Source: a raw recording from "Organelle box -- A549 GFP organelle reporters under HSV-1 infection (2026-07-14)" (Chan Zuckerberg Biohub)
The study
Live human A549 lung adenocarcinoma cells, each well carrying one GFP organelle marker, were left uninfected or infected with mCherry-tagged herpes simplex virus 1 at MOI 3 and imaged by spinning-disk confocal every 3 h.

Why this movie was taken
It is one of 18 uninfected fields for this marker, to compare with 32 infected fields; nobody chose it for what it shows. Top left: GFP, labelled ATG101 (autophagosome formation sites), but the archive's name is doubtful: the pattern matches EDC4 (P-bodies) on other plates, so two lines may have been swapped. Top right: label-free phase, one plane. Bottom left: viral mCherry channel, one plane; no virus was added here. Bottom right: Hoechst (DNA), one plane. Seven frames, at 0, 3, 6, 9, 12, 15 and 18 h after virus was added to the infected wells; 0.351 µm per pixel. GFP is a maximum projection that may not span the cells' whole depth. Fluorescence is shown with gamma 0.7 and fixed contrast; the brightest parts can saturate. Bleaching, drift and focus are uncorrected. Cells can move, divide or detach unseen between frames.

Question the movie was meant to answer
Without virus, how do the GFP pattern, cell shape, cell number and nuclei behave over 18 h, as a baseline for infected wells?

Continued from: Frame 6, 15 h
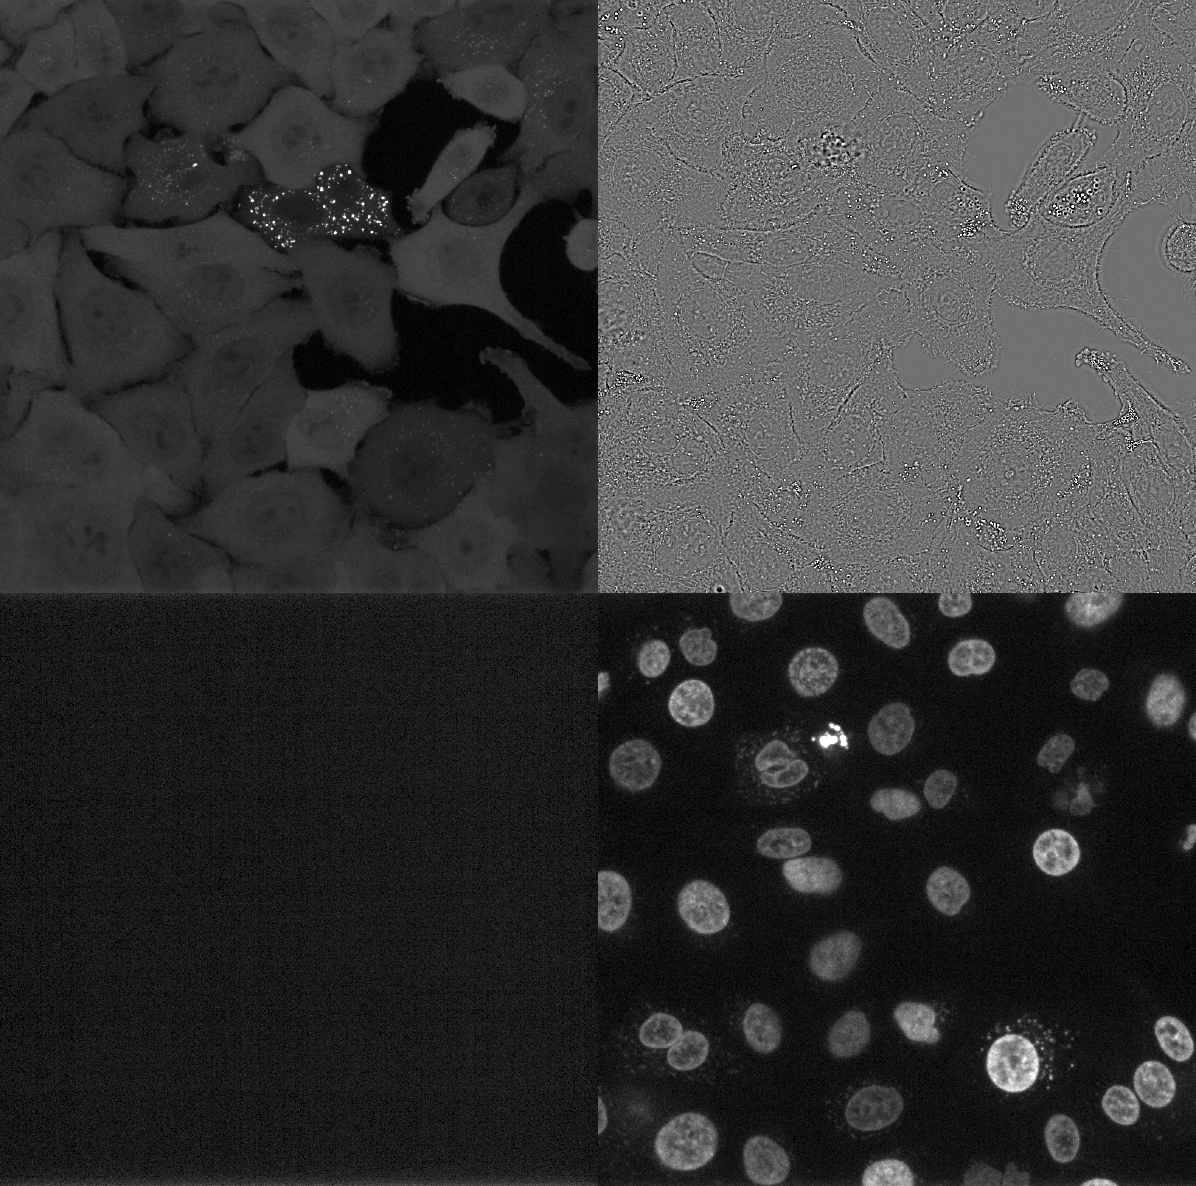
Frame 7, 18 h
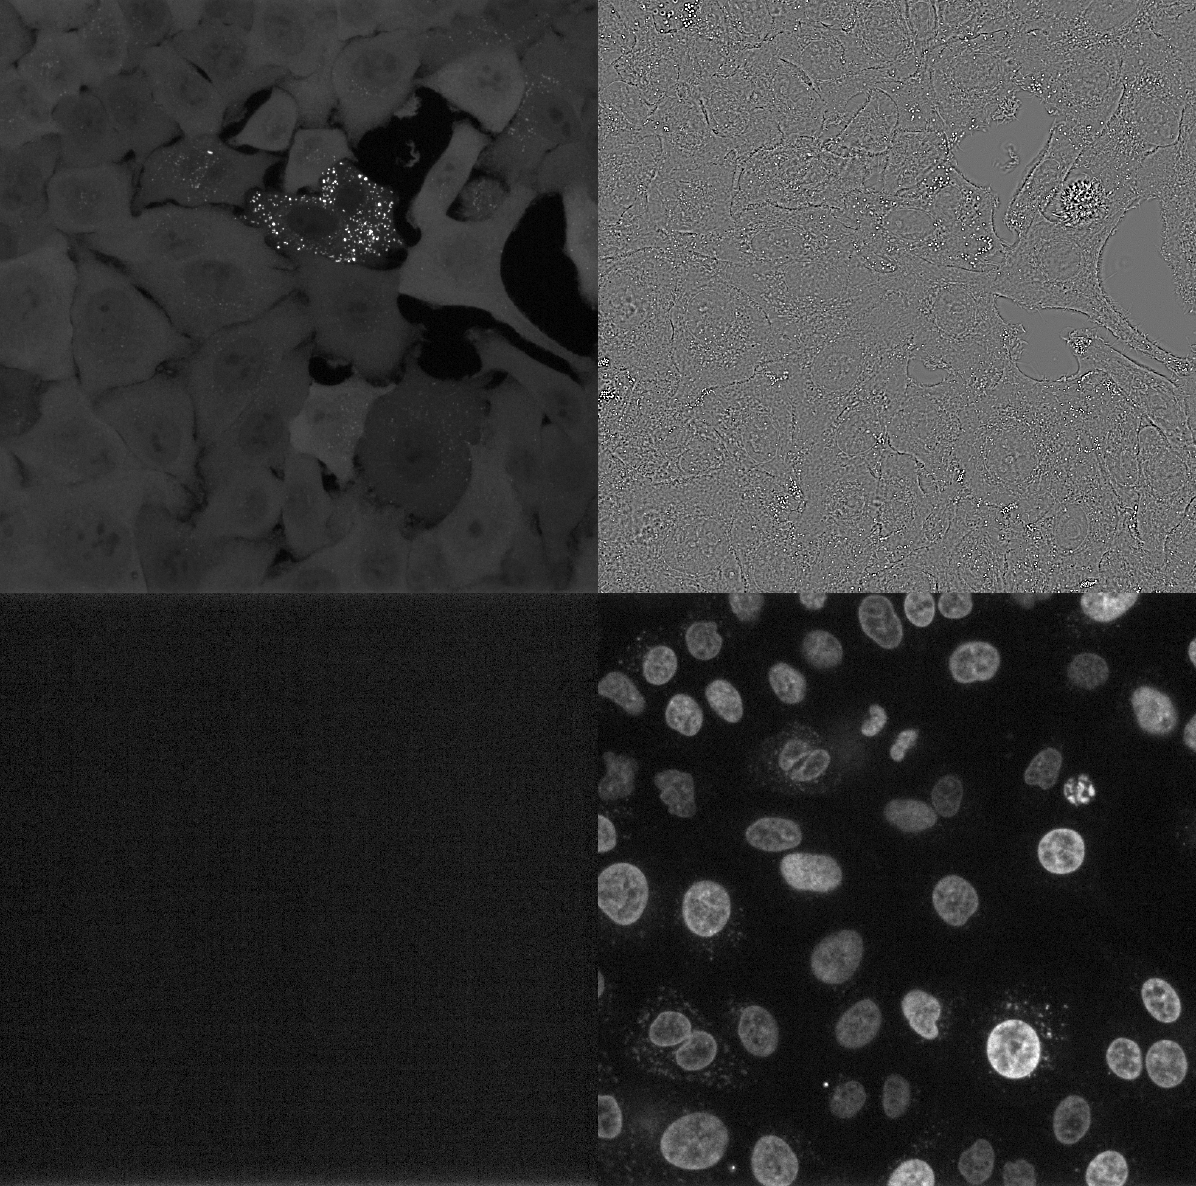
Proliferation has become the dominant change: in at least four places, two smaller nuclei in smaller cells replace one larger nucleus. The pairs are the cell above the focus-packed daughters, two in the upper left and one near the bottom; two lobed nuclei at the left edge may be a fifth. The sisters above the focus-packed pair divided most recently, because their nuclei are small and bent, whereas the others are already oval. All these daughters hold mostly diffuse GFP. The focus-packed daughters stay loaded at least 12 h after their division was detected, so that state persists as neighbours cycle. The rounded cell at the right margin is no longer there; a flat cell occupies its place, as expected if it finished mitosis and re-spread.

The vacuolated cell on the right has rounded into a granular body with several bright Hoechst clumps, probably apoptosis of a cell that had carried an abnormal, lobed nucleus since 0 h. The older apoptotic remnant has left the focal plane; a faint Hoechst haze at its place suggests it lifted off rather than vanished.

The cleft nucleus near the top has enlarged but keeps a notch and a central groove within one outline, favouring a folded single nucleus over two. Spreading cells narrow the gaps further, covering about 93% of the field, so without virus this field grows denser despite occasional death.

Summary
These uninfected A549 cells form a growing, migratory population. Each holds a GFP-tagged protein in a diffuse pool and, to very different degrees, in foci. At 0 h cells covered just over half of the field, many carried small foci, and one was in metaphase with smooth GFP. By 3 h it had given two flattened daughters, and foci had fallen by at least half in cells other than the focus-packed one. Later divisions fell between frames and are inferred from paired small nuclei: one more by 3 h, then one each by 6, 12 and 15 h, and at least four by 18 h. After division, nuclei enlarged and often smoothed as daughters re-spread, and cells came to cover about 93% of the field.

One focus-packed cell divided by 6 h, and its progeny kept that state to 18 h. Three cells probably died. A blebbed one fragmented its nucleus by 6 h and left the focal plane by 18 h. One near the lower right, already degenerating at 0 h, shrank against a neighbour and was gone by 15 h. A vacuolated one, with a lobed nucleus since 0 h, showed clumped Hoechst at 18 h. The frames cannot decide between ATG101 and EDC4.

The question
Partly. Without virus, the GFP pattern is not constant: foci fall sharply between 0 and 3 h and drift lower to 18 h, while one focus-rich lineage stays loaded. The early fall recurs in three other uninfected fields checked, so an early loss of foci should not be credited to virus and 0 h is a poor single baseline. Its cause is unknown; handling recovery is a guess. Diffuse GFP dims by about a quarter once, as cells spread, then recovers to about 90% of its starting level by 12 h, which argues against progressive bleaching as the main cause. Cells flatten, pack together and keep moving protrusions. Visible nuclei rise from roughly 30 to 55, through division plus unmeasured migration and focus changes. Most nuclei stay oval, but small, bent, lobed or fragmented ones occur without infection at several times, including 0 h. The 0 and 18 h frames show the density change best. One field and 3 h gaps cannot give division, death or focus-turnover rates.

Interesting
1. The focus-packed sisters may have become one binucleate cell. They had separate bodies at 6 h, but by 15–18 h they share one outline with nuclei close together. This could be late cytokinesis failure, fusion or simple overlap, and borders between flat neighbours are hard to see anyway. Low confidence; a membrane dye with z-stacks every 10 min would tell.

2. Cells with two nuclei, or one very large nucleus, did not visibly divide in 18 h. A post-tetraploid arrest is possible, since A549 cells are p53 wild-type (PMC7246764), but most ordinary cells did not visibly divide either, and other work finds no tetraploidy checkpoint as such (PMC554097). Low confidence, from about three cells. FUCCI tracking with p21 staining would test it. One lower-left pair of nuclei stayed together without many GFP foci, so binucleation alone does not explain focus load.

3. High focus load persisted across division and through the early loss of foci elsewhere. P-bodies dissolve at mitosis with no memory of number in daughters (PMC3534667), so aggregates, lysosomal accumulation or a heritable change are candidates. The lineage's cytosol is dimmer than in neighbours, about half as bright at 6 h, which argues against high expression alone. Persistence is clear, but the cause is uncertain and it is one lineage. Clonal tracking, FRAP, and co-staining for DCP1A, FIP200 and LAMP1 would distinguish these and help settle the marker's identity.

